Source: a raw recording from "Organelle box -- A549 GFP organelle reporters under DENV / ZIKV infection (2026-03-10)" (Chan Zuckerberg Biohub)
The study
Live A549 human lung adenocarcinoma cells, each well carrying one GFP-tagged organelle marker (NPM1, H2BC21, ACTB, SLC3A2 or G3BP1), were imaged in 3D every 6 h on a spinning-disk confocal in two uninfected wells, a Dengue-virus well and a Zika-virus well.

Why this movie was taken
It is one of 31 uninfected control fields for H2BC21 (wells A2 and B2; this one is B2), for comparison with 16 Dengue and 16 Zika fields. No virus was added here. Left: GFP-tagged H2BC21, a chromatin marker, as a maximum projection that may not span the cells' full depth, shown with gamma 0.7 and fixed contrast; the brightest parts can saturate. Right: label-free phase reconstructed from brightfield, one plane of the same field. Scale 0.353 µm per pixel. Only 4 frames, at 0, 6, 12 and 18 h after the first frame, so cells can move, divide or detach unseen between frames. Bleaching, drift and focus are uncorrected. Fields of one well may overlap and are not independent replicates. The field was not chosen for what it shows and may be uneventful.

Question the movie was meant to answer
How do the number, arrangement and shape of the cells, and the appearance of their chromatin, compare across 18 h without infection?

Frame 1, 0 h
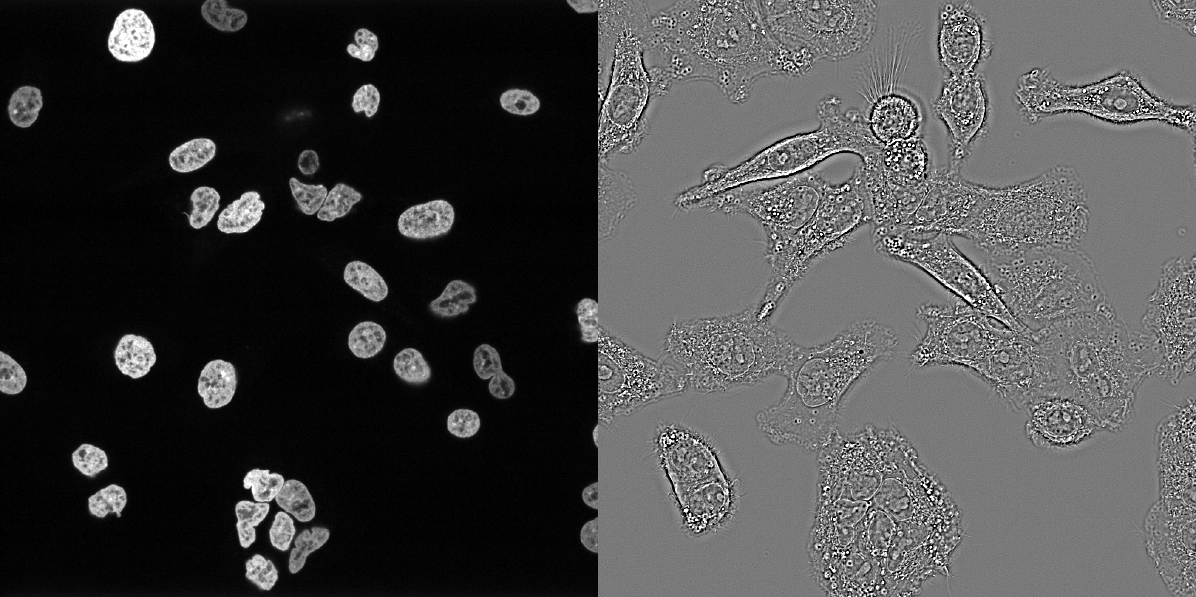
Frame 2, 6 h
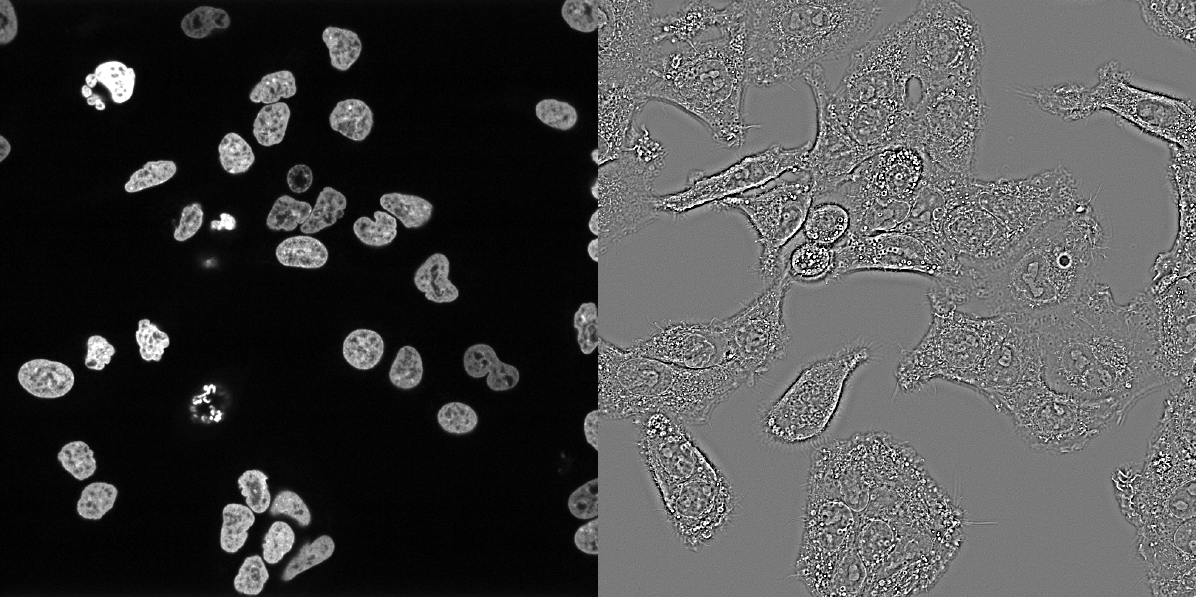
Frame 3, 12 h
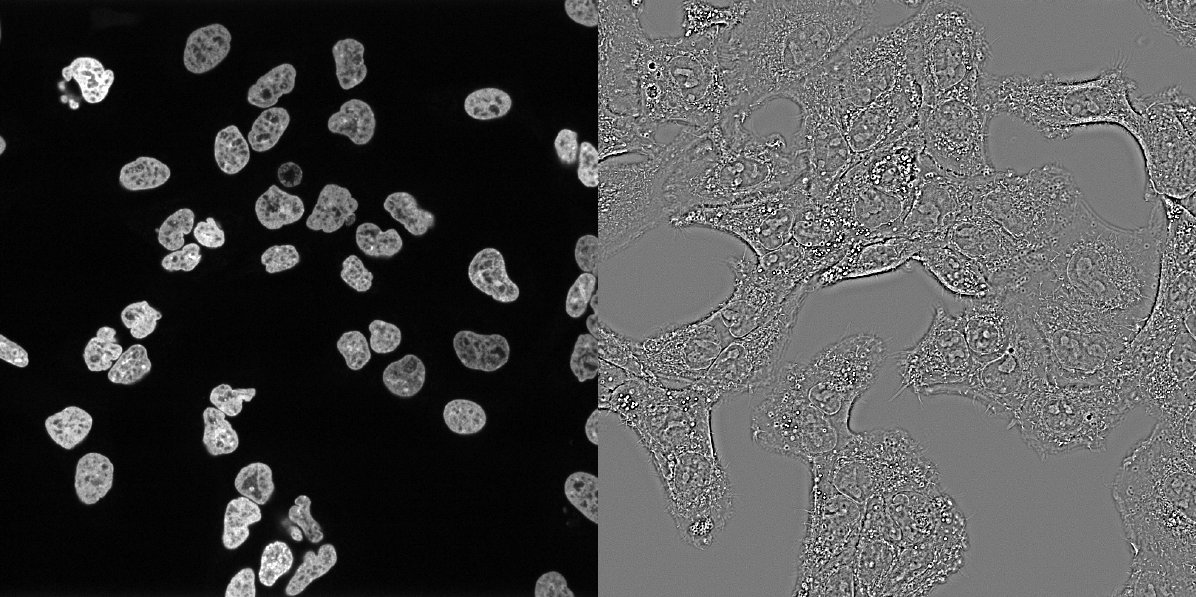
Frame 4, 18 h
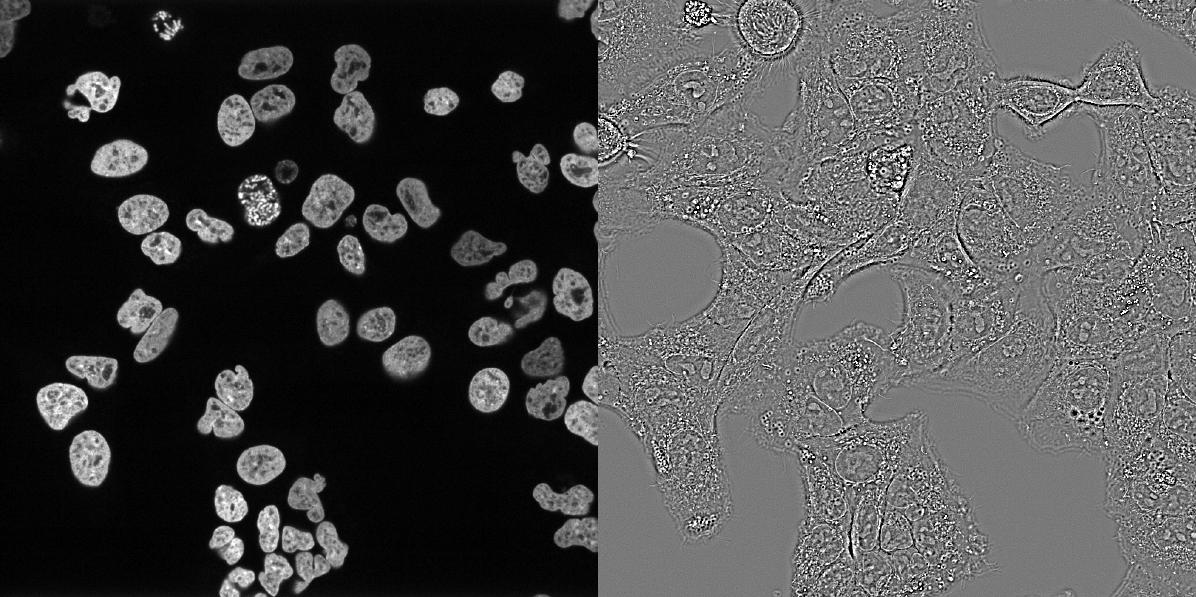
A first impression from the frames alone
A bright nucleus becomes C-shaped with a chain of micronuclei, and its cell survives at least 12 h. Seen: a smooth bright nucleus at 0 h is C-shaped at 6 h, its mouth closed by a string of small chromatin bodies. This layout persists at 12 and 18 h with no sister nucleus and with a spread cell. Inference: mitotic slippage, or chromosomes left around a spindle pole and then enclosed separately, could leave a ring-like nucleus with an arc of micronuclei. The mouth may house the centrosome. Reshaping without mitosis is also possible. Stability of the chain suggests that the bodies neither rejoin nor are quickly cleared.

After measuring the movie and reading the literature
A large nucleus becomes a beaded C
In one untreated lung cancer cell, a large bright nucleus changed within 6 h from a smooth oval to a C whose mouth is spanned by small chromatin beads, and the cell stayed flat and intact for another 12 h; how this happened was not filmed, but a mitosis that ended without division is the likeliest cause.

First, what could not be tested: no frame lies between 0 and 6 h, and there is no tubulin, centrosome, lamin or DNA label and no z-stack. The cause is therefore inference, from one cell.

What is seen is solid. At 0 h the upper-left cell has a smooth oval nucleus, the largest single nucleus in the frame and about four times the median H2B-GFP signal. At 6 h it is a C with an almost chromatin-free mouth spanned by four or five small rounded bodies. The layout is recognisable in all three later frames, in a flat cell with clear nucleoli. A bead counter finds 0, 3, 3 and 2 small pieces at the four times. Among 427 nucleus objects in the five other movies it finds no bead-closed C. The shape is rare here, though notched, lobed and micronucleated nuclei are common.

Two parts of the first reading need narrowing. The bodies are not all demonstrably micronuclei: the top one is continuous with the nucleus, and signal between beads falls only to about half of full scale at 6 h. Projection could hide bridges or join touching bodies. Nor is the chain fixed: beads regroup, the lower cluster closes on the body and another lobe grows.

Normal division is unlikely: area at 6 h is 0.91 of the start, against 0.51-0.73 in ten of ten daughters, and no similarly bright sister is near, although the border is 84 px away. The GFP ratio, 0.84, does not decide. It lies just above the brightest daughter (0.80) and below all five undivided nuclei (0.94-1.36), with heavy saturation at 0 and 6 h.

Abortive mitosis of a large cell is the best explanation, about 55%. Slippage is known to turn regular G2 nuclei into deformed G1 nuclei, whereas cytokinesis failure does not (PMC13672370). Chromatin reforming around persistent microtubules can leave a void holding the centrosome (PMC7072206). Interphase reshaping, about 28%, is not excluded: the cell is spread in every frame, area is kept, and deformation continues. Asymmetric division with a hidden sister is about 12%.

Persistence for 12 h is expected, since most micronuclei persist in HeLa H2B-GFP cells (PMC7502055), and void-bearing nuclei are a recognised sign of chromosomal instability (PMC10822581). No paper accompanies the record. What remains new is the geometry in one untreated cell: a clear example of a known class. Five-minute imaging with tubulin and lamin labels and full z-stacks would decide the route.

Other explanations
1. Interphase reshaping without mitosis, about 28%. For: spread in 4 of 4 frames, area kept, top bead continuous with body, lobes still forming at 12-18 h, lobed nuclei common here. Against: several rounded beads at once from a smooth oval; GFP ratio below all five undivided nuclei (confounded by saturation). Not excluded.

2. Asymmetric or multipolar division, sister dim, lost or beyond the top edge, about 12%. For: GFP 0.84 is close to the brightest daughter (0.80); border 84 px away. Against: area above 10 of 10 daughters; similar GFP losses later without division.

3. Apoptosis, about 2%. Against: spread cell and clear nucleoli for 12 h, chromatin signal falling rather than rising.

4. Overlap, projection or focus artefact, about 3%. The C and mouth persist in three frames and move together, and no averaging or splicing is seen. Projection could, however, hide bridges between beads and body or make touching beads look joined, so bead number and separateness are uncertain.

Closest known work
Nearest: PMC13672370 (opened in part). Mitotic slippage gives tetraploid cells with misshapen, variable nuclei; live H2B imaging from G2 to G1 shows circularity and solidity falling; nuclear area similar to endoreplicated tetraploids; cytokinesis failure and endoreplication do not deform nuclei. Same: regular to deformed nucleus, size kept. Differs: induced slippage, other cells, mitosis seen. Left as new: only the geometry (C closed by beads) in an untreated A549 cell, n=1, mitosis unseen.

PMC7072206 (opened passages): excess TPX2 gives doughnut nuclei around persistent microtubules, centrosome often inside. Same: chromatin around a void. Differs: overexpression, RPE-1, daughters after telophase, no increase in micronuclei.

PMC10822581 (opened): toroidal nuclei and micronuclei as chromosomal-instability markers; toroids in 80% of screened lines. Differs: fixed cells, closed ring.

PMC7502055 (opened): HeLa H2B-GFP; most micronuclei persist, degradation or extrusion rare. Same: persistence. Differs: etoposide and its controls.

PMC12669695 (opened passages): Aurora A inhibition bends segregated chromosomes around spindle poles. Differs: perturbed, segregated sets.

Verstraeten 2011 (donut nuclei, centrosome separation defect): seen only as a citation in a check, not opened.

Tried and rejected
A hole/ring detector gave 183 hits over six movies, mostly nucleoli and notches, and was not used as a rate; the bead counter in a check replaced it. Drift by phase correlation was inconsistent and not used. Four of nine division pairs in a check were discarded because nuclei merged in the mask. GFP sums as DNA content were rejected: daughters summed to 0.78-1.40 of the parent. The watershed split the main body at 12 h, so bead fractions then are approximate. The bead counter excludes border nuclei and can miss beads far from a body; it undercounts the target (3 pieces for 4-5 beads seen).

